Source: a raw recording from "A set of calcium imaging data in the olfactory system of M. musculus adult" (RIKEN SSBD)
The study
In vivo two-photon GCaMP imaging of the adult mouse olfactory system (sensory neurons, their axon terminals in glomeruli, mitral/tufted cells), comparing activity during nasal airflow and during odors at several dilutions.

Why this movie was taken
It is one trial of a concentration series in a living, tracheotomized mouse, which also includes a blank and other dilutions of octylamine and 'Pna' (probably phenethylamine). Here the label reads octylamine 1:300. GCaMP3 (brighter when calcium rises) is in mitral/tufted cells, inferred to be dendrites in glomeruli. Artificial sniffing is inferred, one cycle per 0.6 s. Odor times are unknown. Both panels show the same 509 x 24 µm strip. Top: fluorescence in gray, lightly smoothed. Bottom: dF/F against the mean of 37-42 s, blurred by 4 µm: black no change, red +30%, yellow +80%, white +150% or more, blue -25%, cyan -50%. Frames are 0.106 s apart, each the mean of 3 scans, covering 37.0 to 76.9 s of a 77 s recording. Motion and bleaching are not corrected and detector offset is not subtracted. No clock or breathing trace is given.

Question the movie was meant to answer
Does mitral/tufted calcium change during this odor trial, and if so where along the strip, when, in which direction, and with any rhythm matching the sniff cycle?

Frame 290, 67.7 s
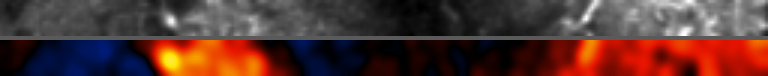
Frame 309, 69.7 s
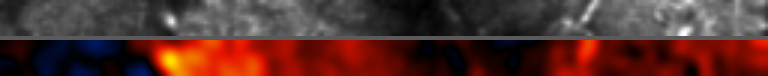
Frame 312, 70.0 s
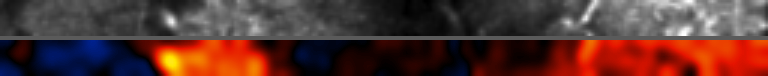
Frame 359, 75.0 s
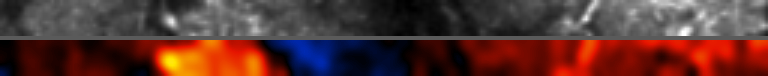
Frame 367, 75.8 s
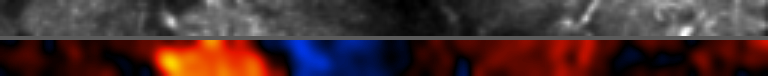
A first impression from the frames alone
Stopping the airflow strengthens the odor-induced plateaus instead of ending them. Both plateaus had been easing or cycling, but when the sniff rhythm vanishes near 70.1 s they rise again. The outer part goes from about +37-40% to +50%, and the bright-process end from about +29% to +43% near 72 s. In the blank, the bright-process end instead falls by about 15 points at this moment. Sniff drive may therefore have been restraining these tufts through rhythmic local inhibition, so its loss releases an already persistent state. The same manipulation would then act in opposite directions depending on recent odor history. Odor trapped in still air, or a focus shift when the pump stops, are alternatives.

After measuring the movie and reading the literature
Some odor-bulb patches brighten after apparent airflow stop
In one mouse, as the nasal airflow rhythm ended, the most strongly airflow-driven patch of the olfactory bulb dimmed in all five trials; a neighboring patch brightened by clearly more than its earlier swings and the strip-wide drift in 2 of 4 odor trials, and the far-right end brightened in only 1 of 4.

Tests that could not be run come first: no flow trace, no calcium-insensitive reference, no inhibition block, no odor purge, one blank and one mouse. Cause is therefore untested. A test that came out against the finding: in its own movie the middle-patch and spot steps lie within their earlier fluctuations.

What is seen: the 1.67 Hz rhythm ends near 70.0-70.1 s in 5 of 5 movies, and the sniff-driven patch drops in all five. A scheduled flow stop is inferred.

In octylamine 1:300, the outer middle patch stops sagging and recovers from 59% to about 80%, below its earlier peak near 90%. The right end rises from 27% to 58%, beyond its earlier range, then falls away by the end. The blank's right end drops 25 points. So the observation is there, more firmly at the right end than in the middle patch.

Across movies the two parts separate. The right-end rise occurs in 1 of 4 odor trials. The outer middle patch steps up in 4 of 4 odor trials, but only 2 of 4 (Pna 1:100, +61; octylamine 1:900, +51) exceed both its own earlier range and the comparison patch at x 460-540. Pna 1:2700 (+11) rises less than that patch (+16.5). The blank has no prompt rise (-3); its late +15 is smaller than the comparison patch's +28, so it is not evidence for patch-specific release. The largest rise, in Pna 1:100, came without a plateau and began about 0.4 s before the rhythm ended in the middle patch (spot: 70.11 s). The first reader's idea that stopping flow releases an existing persistent state is thus not required.

Could processing have made it? Contrast and gamma alter size but not direction in the main movie, as does an assumed detector offset. Averaging three scans blurs timing by about 0.1 s. Baseline division cannot make a step at 70 s. The excerpt starts at 37 s, so the earlier state is unseen, and it ends 7 s after the stop. Uncorrected depth shift or blood volume could add to the slow rise of comparison patches in 5 of 5 movies; structure also changes slightly.

Release from flow-driven inhibition (about 35%) and a slow odor off-response or retained odor (about 35%) fit similarly well. Against the former, the middle patch is nearly in phase with its driven neighbor; against the latter, the odor-driven neighbor falls at the stop.

The nearest paper opened, PMC13066794, reports persistent mitral/tufted off-responses and suggests release of inhibition. What may be new is only the timing near airflow stop. The likely source, Iwata 2017, was seen only as a citation, so it may already show this.

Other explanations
1) Slow odor off-response, or odor held in still air: about 35%. For: large only after odor; octylamine 1:900 was already climbing before the stop and Pna 1:100 begins 0.4 s early. Against: the odor-driven sniff patch falls in 4 of 4 odor trials, though other glomeruli need not follow it.
2) Depth or tissue shift, or a blood-volume change, when flow stops: about 20% as the main cause. For: left and x 460-540 patches rise late in 5 of 5 movies, blank included; structural correlation drops slightly at the stop, most at the right end of the blank (0.991 to 0.898); local shifts reach 0.3 px at the stop in the main movie and 0.46-0.56 px after it in Pna 1:100. Against: a transient one-trial right-end rise and a 61-point step in one patch are hard to get from such shifts.
3) Coincidence with plateau fluctuation: about 10% over all, but not excluded for the middle patch and spot in the main movie, nor for the spot in octylamine 1:900 (+52, range 9 to 60).
4) The first reader's version, release of an already persistent state: not needed, since Pna 1:100 had 2.7% at 63-66 s and 14% just before the stop, then rose to 111%. Within the 35% for release, under 10% for this form.

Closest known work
PMC13066794 (opened in passages) is nearest: mouse mitral/tufted glomerular off-responses persist after odor, and release of odor-evoked inhibition is suggested. Same: dendrites in glomeruli, excitation after stimulus end. Differs: awake mice, odor end rather than airflow end. Left as possibly new: timing near the airflow stop, in 2 of 4 odor trials for one patch and 1 of 4 for the right end.
PMC3027679 (opened in passages): in rats, suppressing nasal airflow abolishes the respiration-linked slow bulb rhythm, and flow changes alter odorless mitral/tufted patterns. Differs: the passages read show no calcium rise at flow stop.
PMC7378796 (opened in passages): sniff-locking of sensory and output neurons, inhalation-linked hyperpolarization in putative tufted cells; cites Iwata 2017. Differs: the passages read describe no flow stop.
PMC3578271 (abstract opening only): juxtaglomerular neurons code odor offset. Differs: other cell types.

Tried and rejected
Global gain or saturation: rejected (neighbors move oppositely; clipped pixels 0.8% or less). Display gamma, an assumed detector offset, or the gray rendering creating the direction: rejected for the main-movie step. Large in-plane movement: rejected, but small shifts exist. A required plateau: rejected by Pna 1:100. The right-end rise as a general odor effect: rejected, 0 of 3 other odor movies. My earlier use of the blank's late middle-patch rise as support: withdrawn, because comparison patches rise as much. Earlier wording that local shifts were 0.3 px or less applies to the main movie only. Depth shift and blood volume cannot be excluded without a reference channel.

